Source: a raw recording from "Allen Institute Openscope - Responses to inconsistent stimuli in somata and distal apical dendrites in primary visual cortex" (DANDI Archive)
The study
Head-fixed mice on a running disc were habituated over days to repeating, consistent visual sequences. Inconsistent events were then introduced during two-photon imaging of pyramidal neurons in primary visual cortex, in cell bodies or distal apical dendrites of layer 2/3 or layer 5. It asks how each compartment responds to pattern-violating stimuli, and how this changes with experience.

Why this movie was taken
It is one of 50 sessions from 13 mice, not picked for what it shows and possibly uneventful. Awake female, 84 days old, Rbp4-Cre_KL100;Camk2a-tTA;Ai93; layer 5 distal apical dendrites, 20 µm deep. GCaMP6f brightens when calcium rises with activity. Left: fluorescence, fixed contrast. Right: dF/F against each pixel's median in this clip, 0% black to +235% white, dim pixels damped. Pixels 1.04 µm; 160 frames over 47.46 s, each averaging 9 raw frames (about 0.3 s), so faster changes are blurred. Single plane, motion-corrected by the authors, lightly smoothed; bleaching not corrected. Gabor images A, B, C, D then grey, 0.3 s each, repeat every 1.5 s from 1.1 s; an inconsistent image replaces D at 15.6, 17.1 and 18.6 s. Running speed and pupil diameter were also recorded: running mainly about 16 to 24 s, pupil 0.48 to 1.10 mm.

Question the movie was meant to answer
Does calcium in these dendrites change during the clip, where and when, and does any change line up with the image sequence, the inconsistent images, running or pupil size?

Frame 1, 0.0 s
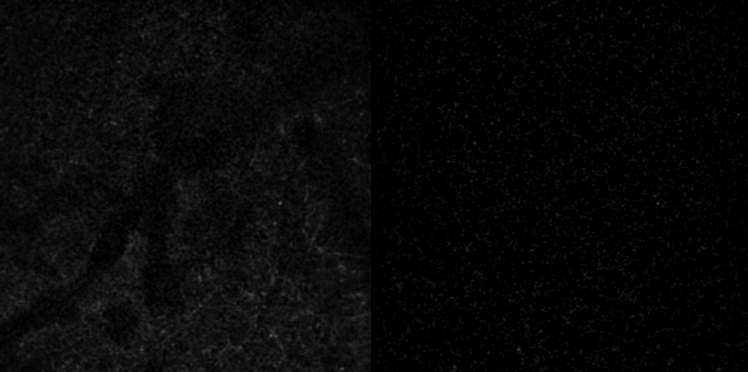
These are the apical tufts of layer 5 pyramidal neurons in layer 1 of visual cortex, 20 µm below the surface and several hundred micrometres above their cell bodies. GCaMP6f outlines thin dendrites and bright points, probably varicosities or spines, most clearly in the lower right of the tissue. The dark branching bands are most likely surface blood vessels and their shadows, which carry no indicator.

Layer 1 is where long-range feedback axons meet these tufts. Work elsewhere shows that calcium enters tuft branches through NMDA receptors and voltage-gated channels, during local dendritic spikes or when somatic spikes back-propagate. A tuft signal can therefore reflect top-down input, the cell's own output, or both. The experiment asks whether replacing the expected D image changes that signal, against a background where running and arousal can also alter it.

At this moment, before the first sequence listed at 1.1 s, the tufts are near resting calcium. The dF/F map holds only fine scattered speckle, most of it probably photon noise, and no connected branch stands above its own median. Dim baseline fluorescence fits GCaMP6f at low calcium, so inactive dendrites may be present but hard to see.

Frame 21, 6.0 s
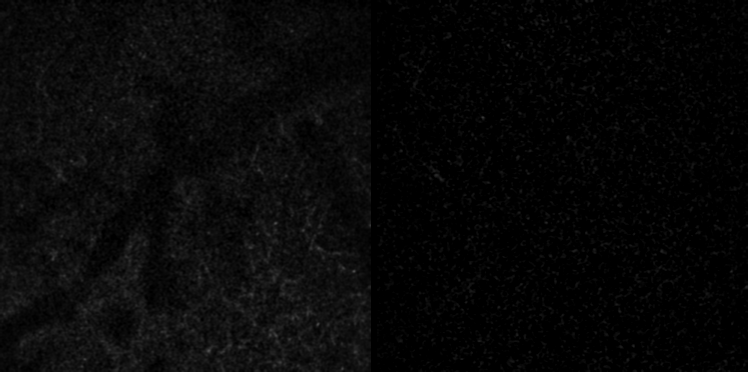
Calcium rises in short succession in several groups of tuft branches, and the tissue then stays near rest. At 0.9 s two short segments, one beside the small vessel and one at the tissue edge, brighten with a fainter branch far across the tissue. The main event comes at 1.5 to 1.8 s, when a branch near the vessel, a long curved one beyond it and several compact pieces in the lower tissue rise together. They have largely faded by 2.1 s, as a different curved branch on the small vessel takes over, and all are near rest by 2.7 s. Such quick falls fit GCaMP6f reporting brief spiking.

Pieces that rise in step are probably branches of one tuft entering and leaving the plane. In layer 5 of visual cortex elsewhere, most tuft transients were shared across branches and about 3% were confined to one (PMC6974354), so tuft-wide spikes are likelier here than isolated local ones, though no branch can be traced to its parent neuron.

The 0.9 s rise precedes the 1.1 s cycle. The 1.5 to 2.1 s rises span B to D, but the next cycles light only a tiny site at 5.4 s and faint far-side branches at 6.0 s. With the mouse still, spontaneous or sparse, unreliable input fits best so far.

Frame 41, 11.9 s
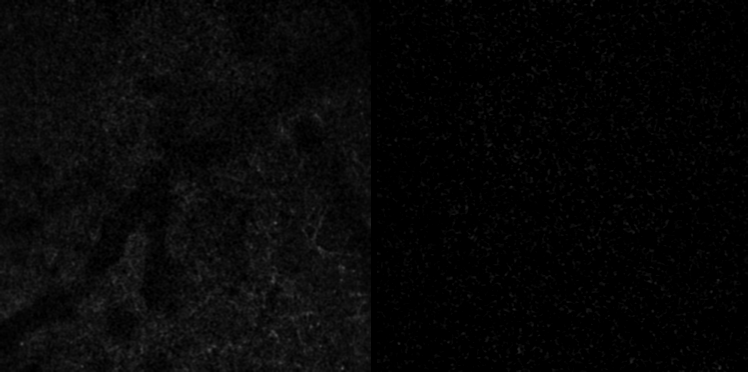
Calcium rises in a scattered set of tuft branches between 9.9 and 11.3 s, with near-rest activity on either side. Before that, only a small spot beside the vessel fork (6.9 s) and one short far-side segment (8.1 s) brighten. At 9.9 s a longer straight far-side branch, a compact site near the vessel, a short piece within the fork and an oblique branch below it are raised together. Other far-side and upper branches join from 10.2 s, and the oblique one is brightest at 10.7 s, from renewed spiking rather than slow decay. As these fade, a separate group lights at 11.3 s for a single sample: a lower oblique branch, an edge branch and several compact sites. All are near rest at 11.9 s.

This turnover suggests different neurons' tufts active in loose succession, perhaps through shared feedback or grouped somatic firing, though chance overlap is possible.

The images explain little: 9.9 s falls at the end of D and 11.3 s in D, but D lights one segment at 8.1 s and almost nothing follows at 6.9 s. The mouse is still and no inconsistent image has appeared, so neither is needed. The pupil averages 0.60 mm from 10 to 12 s against 0.50 mm just before, so slightly raised arousal may contribute.

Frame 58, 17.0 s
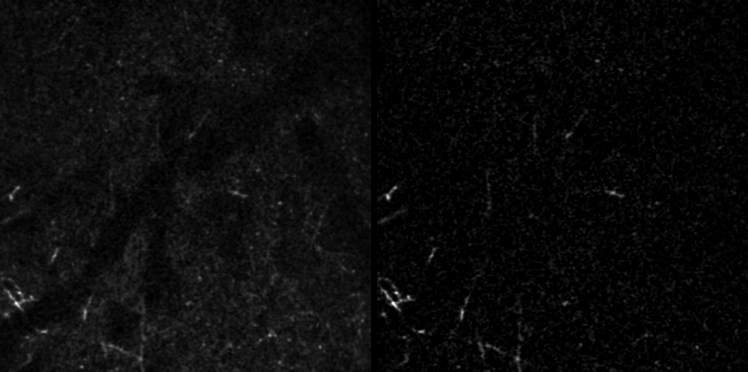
Tuft calcium rises across far more branches than before, after near-rest activity from 11.9 to 15.2 s. At 15.5 s a long, forked dendrite beside the vessel lights along its connected length, with a very bright hooked segment below it and compact sites, and all stay bright to 16.4 s. The held, connected signal suggests repeated regenerative spiking in at least part of one tuft. A far-side group joins at 16.1 s and grows as the near-vessel dendrites fall back by 16.7 to 17.0 s; further branches switch on at 16.7 s, so different dendrites are recruited in turn. Diffuse fluorescence also rises throughout the field from about 15.2 s and stays raised, probably many unresolved tuft branches becoming more active.

The first group is already at almost full strength in the 0.3 s sample starting at 15.5 s, and the tissue begins to brighten one sample earlier. The 15.6 s inconsistent image is therefore unlikely to have started it. Running begins at about 16 s and the pupil widens from 0.56 to 0.75 mm between two-second averages, so an arousal change around the start of running fits better. The 16.7 to 17.0 s activity also precedes the second inconsistent image. Resting dendrites stay in view, which argues against a large depth shift.

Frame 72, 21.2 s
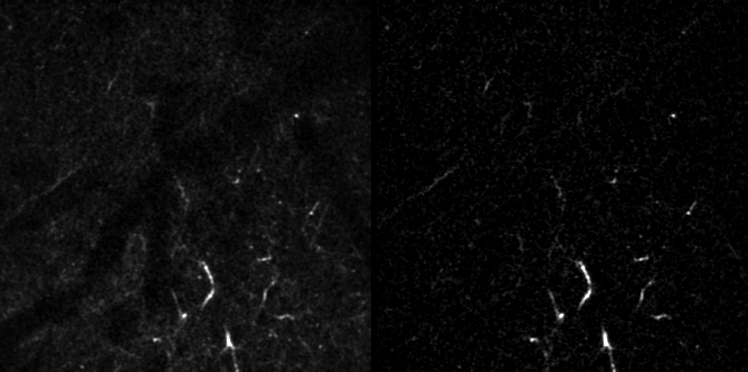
Tuft activity continues in successive groups of branches, with lulls between them, while the mouse runs. By 17.6 s only part of the far-side group stays raised. From 18.2 s a branching dendrite near the vessel, a long curved one and bright compact pieces farther down rise, peaking at 18.5 s. Branches around the small vessel join at 18.8 s and lead at 19.1 s. The first set is the same one that lit at 1.5 to 1.8 s, and a small-vessel branch followed it then too, now stronger. Each set is probably one neuron's tuft or a few with common input, driven this time in a more aroused state. Other branches rise at 19.7 s, upper compact sites peak at 20.3 s and fade by 20.6 s, and many lower branches rise strongly at 21.2 s.

This weakens a surprise account. Activity falls after the second inconsistent image, the 18.2 s group starts before the third, and the 21.2 s rise comes during consistent images.

Large rises at 18.2, 19.7 and 21.2 s, like the new branches at 16.7 s, come 1.5 s apart and near B. The image cycle may therefore pace recruitment while arousal raises excitability; the dendrites recruited differ, perhaps because mean orientation changes between repeats. Resting landmark dendrites remain visible, so depth movement is a weak explanation.

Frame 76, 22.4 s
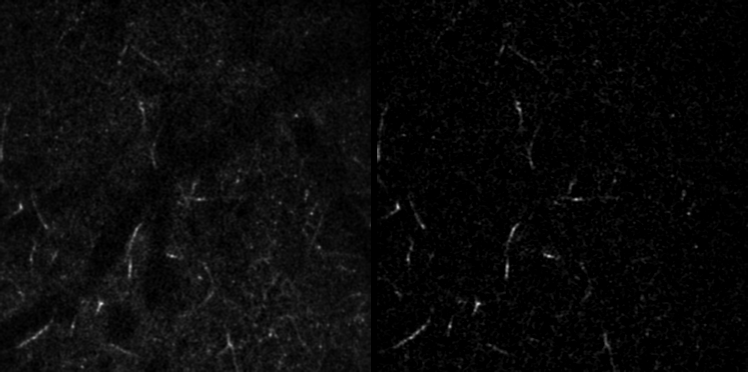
Calcium falls in one group of tuft branches and rises in another, so the turnover seen during running continues. The strong lower group holds through 21.5 s, and a short segment near the edge brightens further. By 21.8 s most of the group has dropped to about 40% of its peak, while that segment stays bright and branches on the opposite side of the large vessel rise, a far-side set already active at 16.7 and 19.1 s. After a relative lull at 22.1 s, a different scattered set lights at 22.4 s, including a long dendrite beside the vessel and short pieces on both sides of it.

The rapid drop fits a brief burst of spiking followed by calcium clearance and GCaMP6f decay: the lower group is near 15% one sample later. Movement is a weaker explanation, because resting texture away from the active branches and the outline of the tissue within the vessel fork are preserved throughout. The fine resting points become easier to see as the bright group fades. The curved dendrite nearly vanishes and keeps its position when it returns faintly.

Only consistent images are showing, so surprise is not required.

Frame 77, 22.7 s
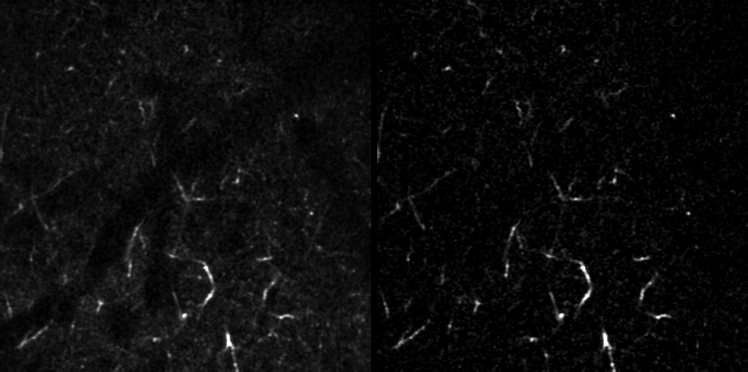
Calcium rises together in many tuft branches within one 0.3 s sample, and the lower set that fired at 21.2 s fires again. The curved dendrite, barely above rest at 22.4 s, is now bright along its length. The Y-shaped dendrite below it brightens steeply, and the same separate pieces beside them switch on. Such broad, repeated filling suggests regenerative spiking in one tuft, or in a few neurons with common input.

The short segment that meets the curved dendrite was already lit at 22.4 s with the long dendrite beside the vessel and other scattered branches, but was dark at 21.2 s when the curved dendrite fired. It probably belongs to another neuron's tuft crossing there, rather than being where a wave began. That scattered set stays raised in place, so two groups now overlap. Resting texture outside the active branches is preserved, which favours calcium entry over movement.

This is the third large rise in successive cycles to fall near B (19.7, 21.2, 22.7 s). The sequence is consistent, so surprise is not needed; image drive acting on aroused tufts remains plausible but unproven.

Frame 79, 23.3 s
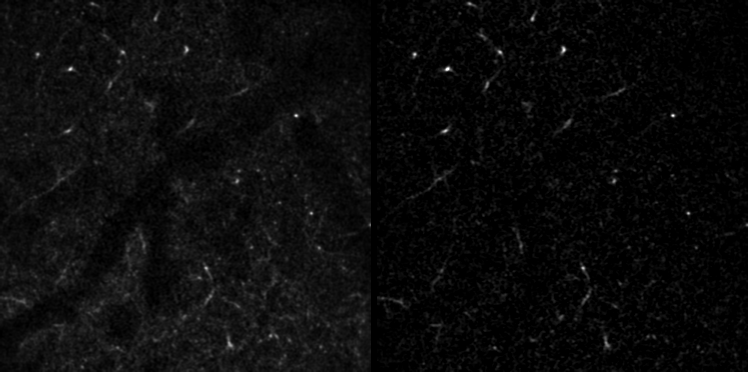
Calcium falls through most of the lower tuft group, ending this burst late in the running bout. The decline is staggered: the long dendrite beside the vessel and part of the forked branch have largely faded by 23.0 s, while the curved and Y-shaped dendrites stay strong and a short branch beside the curve lights up briefly. By 23.3 s these have dropped to about half. Over the same samples compact sites and short segments across the large vessel rise, the same upper set that peaked at 20.3 s.

Different timing suggests that spiking stopped earlier in some neurons than in others, followed by calcium clearance. The upper set is active again rather than merely exposed: its members repeat in place, and resting texture outside the active branches matches that of quiet moments. Fine points become more visible in the lower tissue because the brighter dendrites over them fade. Compact sites are perhaps dendrites passing steeply through the plane.

The collapse spans C and D of a consistent sequence, about half a second after the rise near B. That timing is what a brief response in each cycle would give, but different dendrites take part from cycle to cycle.

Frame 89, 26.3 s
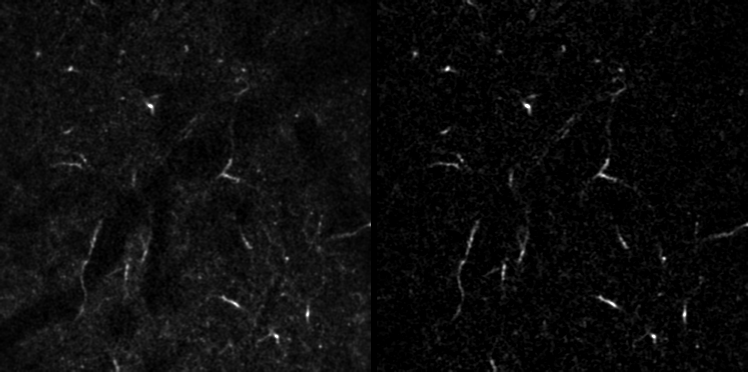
Tuft calcium drops almost to rest after the burst, then rises in two bouts in different sets of branches. The tissue is fairly quiet at 23.9 s. At 24.2 s a short, very bright segment, an oblique branch and a forked dendrite light up in the lower tissue with a far-side group seen earlier during running; most are nearly gone by 24.8 s, which fits brief spiking. Only a few weak branches are raised at 25.7 s.

At 26.0 s a lower oblique branch, an edge branch and compact sites rise, the group that lit for one sample at 11.3 s. At 26.3 s dendrites along and across the large vessel and the upper compact set join them. The branches lie over the vessel's dark band, but the band keeps its contrast and resting texture elsewhere is unchanged. They are also several times brighter than any resting dendrite, so new calcium is much likelier than branches merely entering the plane.

The 24.2 s rise is another near B, one cycle after 22.7 s. The next starts later, in C, and B at 25.7 s is nearly quiet, so any pacing by the images is loose. Running has mostly ended, but the pupil is wide (1.06 to 1.10 mm), so lingering arousal could sustain this activity.

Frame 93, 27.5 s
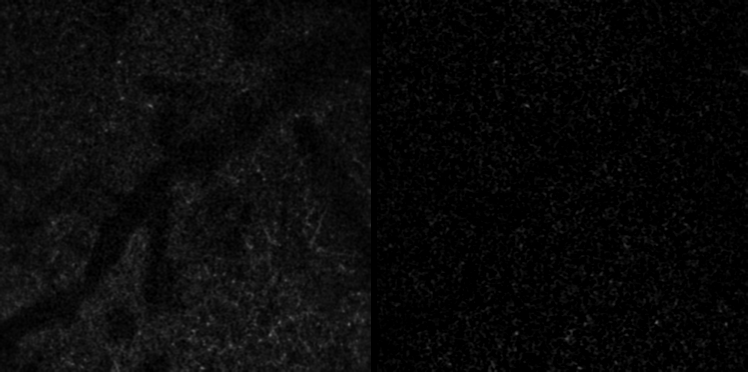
The tufts return to rest over about 1.2 s as calcium clears from one group of dendrites after another. The lower oblique branch, edge branch and compact sites fall sharply by 26.6 s. The forked dendrite beside the vessel and several central branches along it hold until then, drop to about 60% by 26.9 s and to a fifth by 27.2 s, and are at rest at 27.5 s. Spiking therefore probably stopped about 0.3 s earlier in the first group than in the second, which suggests at least two neurons or sets of neurons.

Movement back to a usual depth is not needed to explain the fade. Each branch dims without changing position, at a pace GCaMP6f decay allows, and the resting points, Y-shaped landmark and vessel shadow are present both while the branches are bright and after they fade. A small shift cannot be excluded from a single plane.

The fade spans most of a consistent A-to-D cycle, and no new large group is recruited in it. Quiet with the pupil at its widest shows that arousal alone does not drive these tufts continuously.

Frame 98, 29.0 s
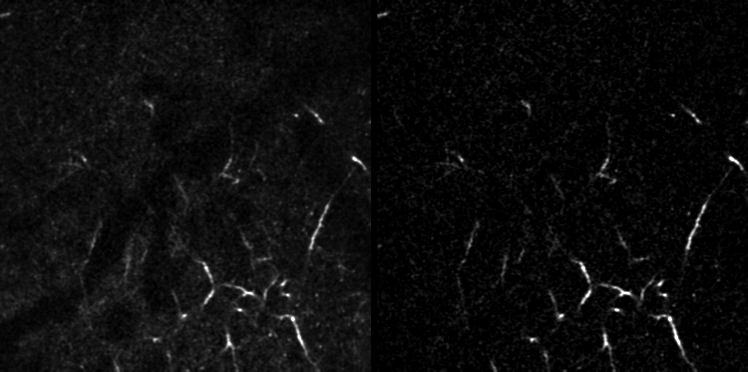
Calcium rises in one tuft branch first, then in one of the broadest groups so far. A curved branch at the tissue edge lights steeply at 28.1 s, stays bright at 28.4 s and has mostly faded by 28.7 s, with only weak company from an oblique branch and a few small pieces. This fits a brief spike burst in one tuft whose other branches lie mostly outside the plane.

At 29.0 s a connected, branching dendrite, a long straight one and many separate pieces appear within one sample. The curved dendrite and its neighbours from 22.7 s are among them, together with weaker branches of the set along the vessel seen at 26.3 s, while the long straight dendrite is new to this group. Several tufts are therefore probably firing together, with regenerative spikes filling whole branches. Resting texture away from them is preserved in every part of the field, and these groups have fired separately before, which a single depth shift would not readily produce.

The broad rise falls around C to D, whereas the previous cycle at this phase was quiet. The mouse has stopped running, but the pupil still averages 1.06 mm, so arousal remains high.

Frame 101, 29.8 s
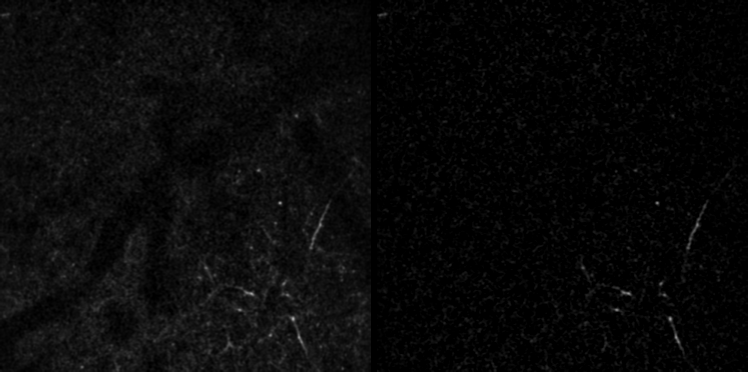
Calcium holds, then clears from a large lower group of tuft branches, the strongest event so far. Far-side and upper pieces fade first, by 29.3 s, while the long straight dendrite brightens further and the connected branching dendrite and its compact neighbours reach their peak. The early fading pieces include the set along the vessel, which probably fired more briefly.

By 29.6 s the curved dendrite has fallen to about half while the straight dendrite and its compact neighbours stay near peak, so at least two neurons, or two sets with different spike timing, take part. All have dropped to about a quarter by 29.8 s, with faint outlines in place. This is the fall expected when spiking stops and GCaMP6f decays. The vessel edge and resting points stay visible throughout, so calcium rather than movement explains most of the change.

The hold runs from D through grey and ends in A of the next cycle. The previous cycle shows no comparable hold, so these dendrites do not answer every sequence. The mouse is not running, but its pupil is still wide, which keeps sustained arousal as a possible cause.

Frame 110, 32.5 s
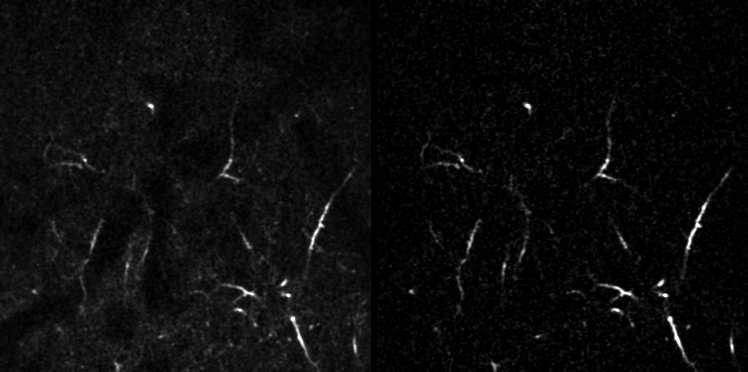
Part of the lower set of tuft branches that lit from 29.0 to 29.8 s fires again, in new company. The tufts are near rest by 30.4 s. A branch along the large vessel brightens at 30.7 s and has gone by 31.0 s, fitting brief spiking, and a few segments rise at 31.6 s.

By 32.2 s the long straight dendrite, its compact neighbours, a far-side branching dendrite and two compact spots are raised. At 32.5 s the straight dendrite and its neighbours are about as bright as at 29.3 s, and the set along the vessel seen at 26.3 s joins them, its thin branches crossing the vessel shadow. The far-side dendrite and the two spots have faded.

The curved dendrite, which shared the 29.0 s event, stays dark. The straight, curved and vessel-side sets can thus fire together or apart, as different neurons would. Dendrites carried in and out by one depth change should not recombine so freely. Resting texture over most of the field matches that of quiet moments, though a small movement is possible.

The rise starts in D and grows into grey. D at 30.7 s lit only one branch, so no fixed response to D is shown.

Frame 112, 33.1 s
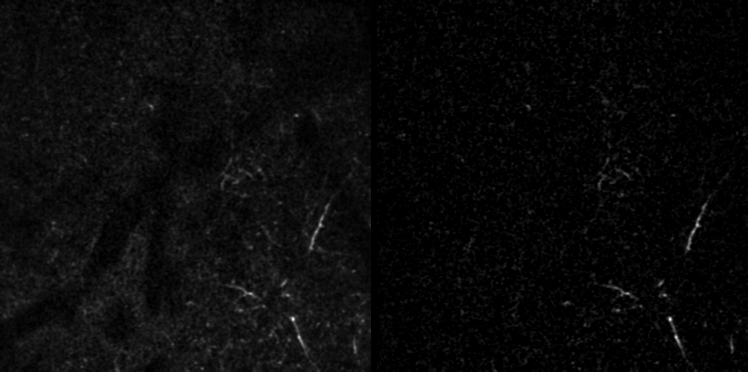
Calcium clears from the lower tuft branches after a hold of about 0.6 s, much as from 29.0 to 29.8 s. Branches along and across the vessel weaken first, by 32.8 s, to about half, while the long straight dendrite, the branching one and its compact neighbours stay at peak. By 33.1 s all of these have dropped to about a third but keep their positions and outlines, which fits GCaMP6f decay after spiking. The vessel-side set probably stopped firing about 0.3 s earlier. Several fine twigs appear around the faded forked dendrite, perhaps weakly active branches of another tuft, though a small depth change could also reveal them.

The straight dendrite, branching dendrite and compact pieces have now risen, held and faded together twice. Shared input could do this, but they may be parts of one neuron's tuft, linked outside the plane and filled by the same spikes. In layer 5 of visual cortex elsewhere, sibling tuft branches are highly correlated (PMC6974354), which favours that reading.

Both holds cover grey and end in the next sequence, two cycles apart, and the intervening cycle lacked this response. Whatever drives these dendrites, they do not fire in every sequence.

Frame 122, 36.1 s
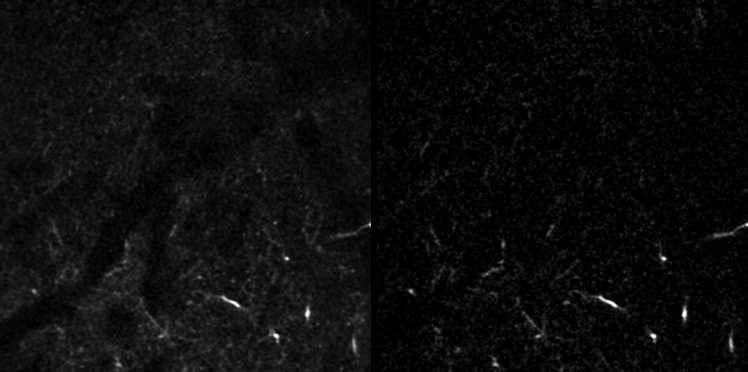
Calcium rises in a widely spread set of tuft branches, falls to near rest for over a second, then rises in another set already seen. Two intense compact sites brighten at 33.4 s as the lower group vanishes. By 33.7 s far-side branches, a segment within the vessel fork and a curved dendrite near the edge are also raised. The long vessel-side and far-side pieces repeat the scattered set of 22.4 s. The curved dendrite falls by 34.0 s and almost all are quiet by 34.6 s, consistent with spiking followed by clearance. The compact sites are perhaps dendrites passing steeply through the plane.

From 35.8 s, and strongly at 36.1 s, a lower oblique branch, an edge branch and three compact sites light, the group of 11.3 and 26.0 s. Its return in the same form suggests one neuron's tuft firing again. Diffuse fluorescence rises throughout the field at the same time, probably many unresolved tufts becoming more active, which makes finer branches easier to see. The vessel fork and resting texture persist, so a depth shift is not needed.

The 33.7 s response spans C and D, yet D at 35.2 s is silent; the 36.1 s rise falls in B, almost silent at 34.6 s. The mouse is not running.

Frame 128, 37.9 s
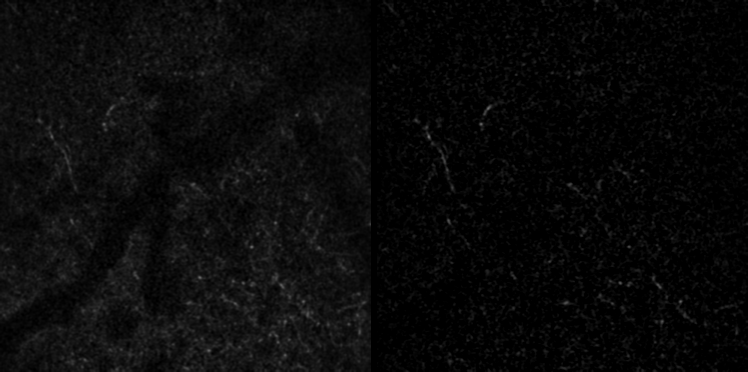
One group of tuft branches stays filled with calcium for over a second, then clears. The lower oblique branch, the edge branch and three compact sites remain near peak from 36.1 to 37.3 s, fall together to about half at 37.6 s and to a tenth at 37.9 s, and are at rest at 38.2 s. That final drop has the pace of the shorter events, so the plateau most likely reflects continued spiking, or dendritic plateau potentials, that stops at about 37.3 s rather than slow decay. The simultaneous fall of separate pieces suggests one neuron's tuft with links outside the plane.

A tissue shift held for the same second is less likely. Resting points and the vessel outline are present during the plateau as well as after it, and the lit branches are far brighter than any resting dendrite. As the bright branches dim, the resting texture simply becomes easier to see.

At 37.9 s a long dendrite and a short curved one brighten weakly across the large vessel, probably in another neuron.

The plateau runs from B through grey into the next A, so no single image accounts for it. The mouse is not running; the pupil averages 0.84 mm, well above its size in the first 15 s.

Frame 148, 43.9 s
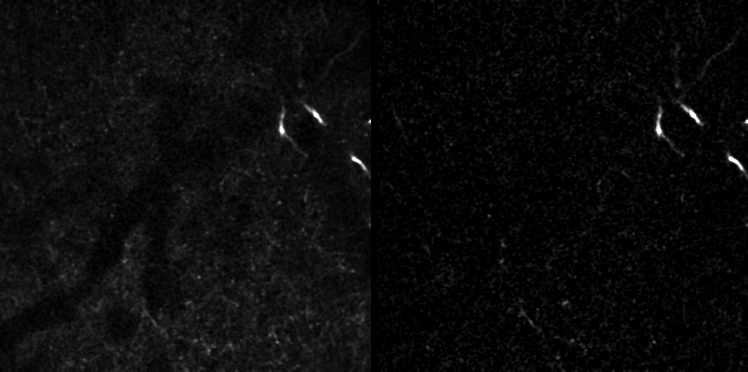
Calcium rises weakly in several tuft groups, then strongly in three successive ones as slow running returns. At 39.1 to 39.4 s the curved and Y-shaped dendrites and compact lower sites are raised. One short far-side branch lights at 40.0 s, and weak, scattered branches follow from 40.6 to 41.8 s, with a forked far-side dendrite at 41.2 s.

At 42.4 s long dendrites light across the far side and lower tissue. From 42.7 to 43.3 s the oblique branch, edge branch and three compact sites are intense, the group that held from 36.1 to 37.3 s; it is at 40% by 43.6 s and near rest by 43.9 s. Segments beside the small vessel and at the edge switch on at 43.6 s, with more around the vessel at 43.9 s. The return of a whole group in place suggests repeated spiking in one neuron's tuft, and resting texture persists throughout.

The mouse runs slowly here, averaging 3 cm/s from 42 to 44 s against 0 to 1 cm/s just before, so locomotor arousal may again contribute; no inconsistent image is shown. The strong rise at 42.4 s falls in C, but C at 40.9 s evokes only weak branches, so the images alone do not set the response.

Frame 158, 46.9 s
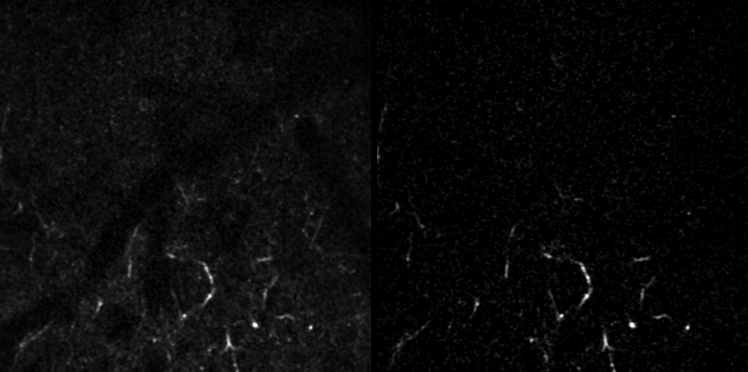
Calcium stays high, then clears, in dendrites around the small vessel, and a separate lower set of tufts rises after about a second near rest. The two segments flanking the vessel part ways: one has nearly faded by 44.5 s, while its partner and the edge segment stay intense to 45.1 s, fall to a third at 45.4 s and are near rest at 45.7 s. They have therefore held for about 1.5 s since 43.6 s, ending at the usual pace of decay, which suggests sustained spiking. The partner and edge segments lit together at 0.9 s too, so they probably share a tuft, separate from that of the other segment. Weak, scattered branches at 44.5 s are brief.

A far-side corner branch lights at 46.3 s. By 46.9 s the curved dendrite is bright along its length, with the forked one below it, compact sites and several branches near the large vessel. The lower group repeats that of 21.2 and 22.7 s, so the same dendrites are probably recruited again. Resting texture persists, favouring real calcium entry.

Running averages only about 1 cm/s here and the pupil about 0.9 mm, so strong running is not required. The 46.9 s rise falls in C, but C at 45.4 s evokes nothing in the lower set.

